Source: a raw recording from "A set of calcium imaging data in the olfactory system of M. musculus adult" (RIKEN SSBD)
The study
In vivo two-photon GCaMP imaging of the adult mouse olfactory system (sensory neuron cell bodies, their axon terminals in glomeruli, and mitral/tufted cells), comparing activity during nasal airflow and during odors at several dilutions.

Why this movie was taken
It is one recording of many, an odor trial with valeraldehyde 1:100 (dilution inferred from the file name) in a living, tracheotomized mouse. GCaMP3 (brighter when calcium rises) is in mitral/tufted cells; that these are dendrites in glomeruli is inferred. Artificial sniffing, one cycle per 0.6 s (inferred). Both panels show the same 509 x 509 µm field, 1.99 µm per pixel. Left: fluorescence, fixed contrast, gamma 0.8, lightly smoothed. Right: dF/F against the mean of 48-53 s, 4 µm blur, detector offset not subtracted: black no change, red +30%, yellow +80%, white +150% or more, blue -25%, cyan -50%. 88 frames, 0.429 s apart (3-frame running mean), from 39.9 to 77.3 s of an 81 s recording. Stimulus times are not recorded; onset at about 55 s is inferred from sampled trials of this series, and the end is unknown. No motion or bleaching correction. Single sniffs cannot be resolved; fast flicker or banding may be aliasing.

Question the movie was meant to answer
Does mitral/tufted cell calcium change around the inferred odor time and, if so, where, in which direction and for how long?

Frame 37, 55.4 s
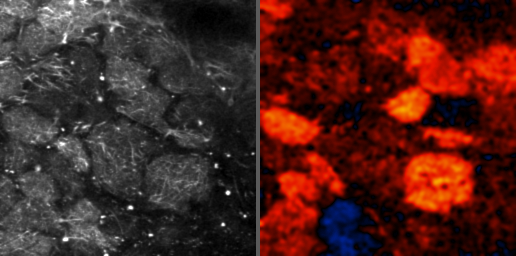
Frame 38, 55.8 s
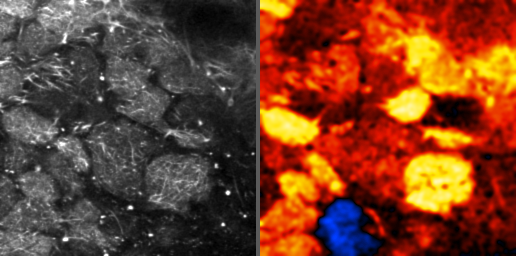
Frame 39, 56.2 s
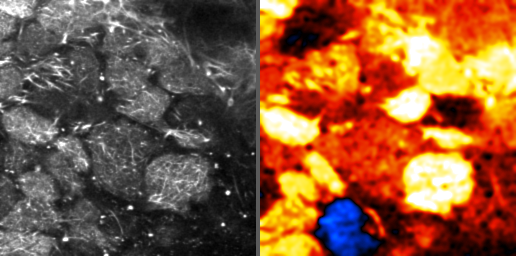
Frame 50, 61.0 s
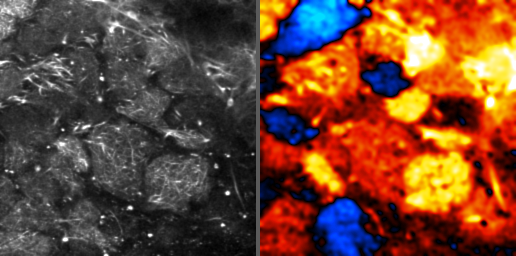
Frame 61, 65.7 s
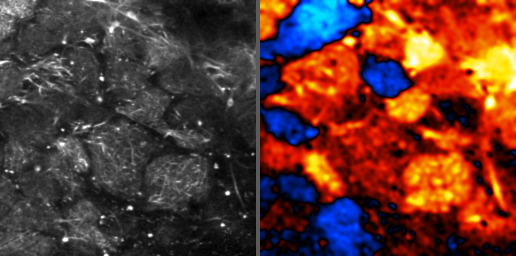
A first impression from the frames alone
Two tufts with nearly matching ON responses and offset falls diverge: only one fires a large second response. Frames: both rise together, peak above 100%, decline, and drop to about 10% by 68.3 s. The small upper-central tuft then climbs to about 70% by 70.9 s, plateaus to about 74 s and fades to about 35% by 77.3 s, while the right-central tuft slides to or slightly below baseline. The clear trough between peaks argues against slow calcium clearance. Inference: OFF excitation is not fixed by ON strength; it may depend on receptor type, on axons escaping block as odor dilutes, or on release from inhibition specific to that glomerulus. A second pass through an effective concentration as odor washes out is another option.

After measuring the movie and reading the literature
Matched odor responses diverge after the odor ends
In one mouse's olfactory bulb, two clusters of nerve-cell branches respond much alike to an odor and both fall when it appears to stop, but one then lights up again for several seconds while the other stays quiet, in three of three trials; the cause is untested.

What decides the mechanism cannot be tested here: there is no odor trace, other odor duration, airflow stop, axon signal or second animal, and odor end is inferred. What follows establishes an event, not its cause.

Each glomerulus gathers axons of one receptor type onto the tufts of its mitral and tufted cells. Must two tufts that respond alike to an odor behave alike when it ends? In this field they do not, in 3 of 3 trials.

In trial 7 the upper-central and right-central tufts have nearly equal signals during odor (1.19 and 1.18 at 58.8 s) and both reach 0.10 at 68.3 s. The first then climbs to 0.7-0.8 and is still at 0.36 at the end; the second settles slightly below baseline. Trials 8 and 9 repeat the divergence, although their ON match is looser and the second peak shrinks. The rise of 0.69-1.04 exceeds the largest pre-odor rise of 0.11-0.17. Registration, duplicate, saturation and ring checks find no artefact, and the second phase reuses pixels active late in the odor (r = 0.83). The three-frame mean can blur the dip but cannot create a second peak.

The first reader's 'only one' holds for the pair. Among 29 strongly excited regions drawn without reference to the rebound, 2 drop and re-rise in every trial: this tuft and one cut by the upper-left image edge. The right edge, which first looked like a third, is inconsistent. Rebound is unrelated to ON strength (Spearman -0.14 and -0.11). With two positive regions, this shows only that strong ON is not sufficient.

The trough excludes slow clearance and counts against plain escape from block or one pass down through a preferred concentration, which predict a direct rise. Two accounts stay close. Residual odor could re-excite sensitive glomeruli after a gap: the two positive tufts share trough frames and fade over seconds. But the upper-central tuft does not consistently start earlier or fall later than its partner, as greater sensitivity would predict. Release from local inhibition fits the trough and known rebound cells, and a suppressed neighbour recovers over the same seconds; but their time courses correlate only 0.15-0.49, and the second phase is long for a rebound.

The nearest paper opened, PMC4219419, reports occasional mitral-cell off-responses; PMC3578271 reports offset and rebound cells around glomeruli. What remains is the matched-ON comparison of whole tufts, in one animal, one field and one odor. The source paper was not found, and its Figure S4 may plot these traces. This is a clean new case of a known kind. Varying odor duration with a photoionization detector in the nasal path would separate the two leading accounts.

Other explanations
1. OFF excitation made in the bulb (release from glomerulus-specific inhibition or rebound firing), about 38%. For: trough before a 2 s rise; the adjacent suppressed glomerulus recovers from about -0.24 to 0 over the same seconds; OFF and rebound cells are known. Against: the neighbour's time course correlates only 0.49, 0.15 and 0.24 with UC from 68.3 s; the phase lasts over 5 s; UC was excited, not suppressed, during odor.
2. Receptor-neuron OFF activity or escape from depolarization block, about 15%. For: UC declines from its peak during odor. Against: escape from block, or a simple second pass through a preferred concentration, predicts a direct rise at offset, not a fall with RC. RC declines similarly and has no second phase. Axons not imaged.
3. Full second odor pulse, under 4%: 27 of 29 strong regions do not re-rise consistently, RC included. A weak pulse belongs to the leading account.
4. Motion, focus, bleaching, saturation or display, under 3%.
5. Slow calcium clearance, under 2%: the signal falls, then rises.

Processing: the 3-frame running mean blurs the dip and can only make it shallower and the rise slower; it cannot make a second peak 2-4 s later. The dF/F baseline of 48-53 s is common to both tufts. Gamma and offset rescale amplitudes but not the order of events. Excerpting cuts off the end of the decay. Single-plane imaging leaves a different cell within the same neuropil possible.

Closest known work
Nearest: PMC4219419 (opened, passages read): two-photon mouse bulb imaging; mitral cells 'occasionally showed off-responses', none detected in almost 1000 external tufted cell-odor pairs. Same: OFF excitation in bulb output cells. Left as new: a whole-tuft signal with ON then OFF, compared with a neighbour of similar ON response.

PMC3578271 (opened, passages): juxtaglomerular OFF cells whose timing followed odor duration; rebound firing in 4 of 7 inhibited neurons. Differs: cell type; no matched-ON tuft comparison in the passages read.

PMC8127944 (opened, passages): M/T glomerular imaging; includes 1 s after the plume because inhibition can cause excitatory rebound in tufted cells. Differs: offset dynamics excluded from averaging.

PMC3610170 (opened, passages): M/T glomeruli, GCaMP2; offset 'responses' from sniff bursts in awake mice. Here sniffing is artificial (inferred) and most glomeruli do not re-rise.

PMC8059884 (opened, passages): diverse glutamate dynamics on M/T dendrites; no rebound after offset in the passages read.

PMC11908152 (opened, passages): concentration responses that rise then fall in M/T glomeruli, attributed in a model to lateral inhibition; no offset analysis found.

PMC5890244 (opened, passages): sister M/T diversity, first sniff only.

PMC9925048 (opened, passages): locust receptor neurons with offset motifs.

PMC4585128 (opened): no match to the offset terms searched.

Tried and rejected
- Haze from bright neighbours: ring barely rises.
- Different dendrites for ON and OFF: patterns nearly the same; a different cell in the same neuropil is not excluded.
- Rebound following ON strength: no correlation.
- UC as the only tuft: rejected, the upper-left tuft does the same 3 of 3.
- Right edge as a third consistent case: dropped, 1 or 2 of 3 trials by region.
- Neighbour resuming weak suppression after offset as support for residual odor: dropped as too near noise.
- UC simply being more sensitive than RC: onset and offset timing do not support it consistently.
- Other late events: a lower-left region (x27, y179) rises by 0.26-0.46 late, without a drop from a sustained response, and the tuft at x108, y44 rises with little trough; neither counts as drop and re-rise.
- Needed but impossible here: odor trace, varied duration or concentration, airflow stop, axon imaging, other animals.
- Literature: ten searches, openly licensed papers only; source paper not reached.

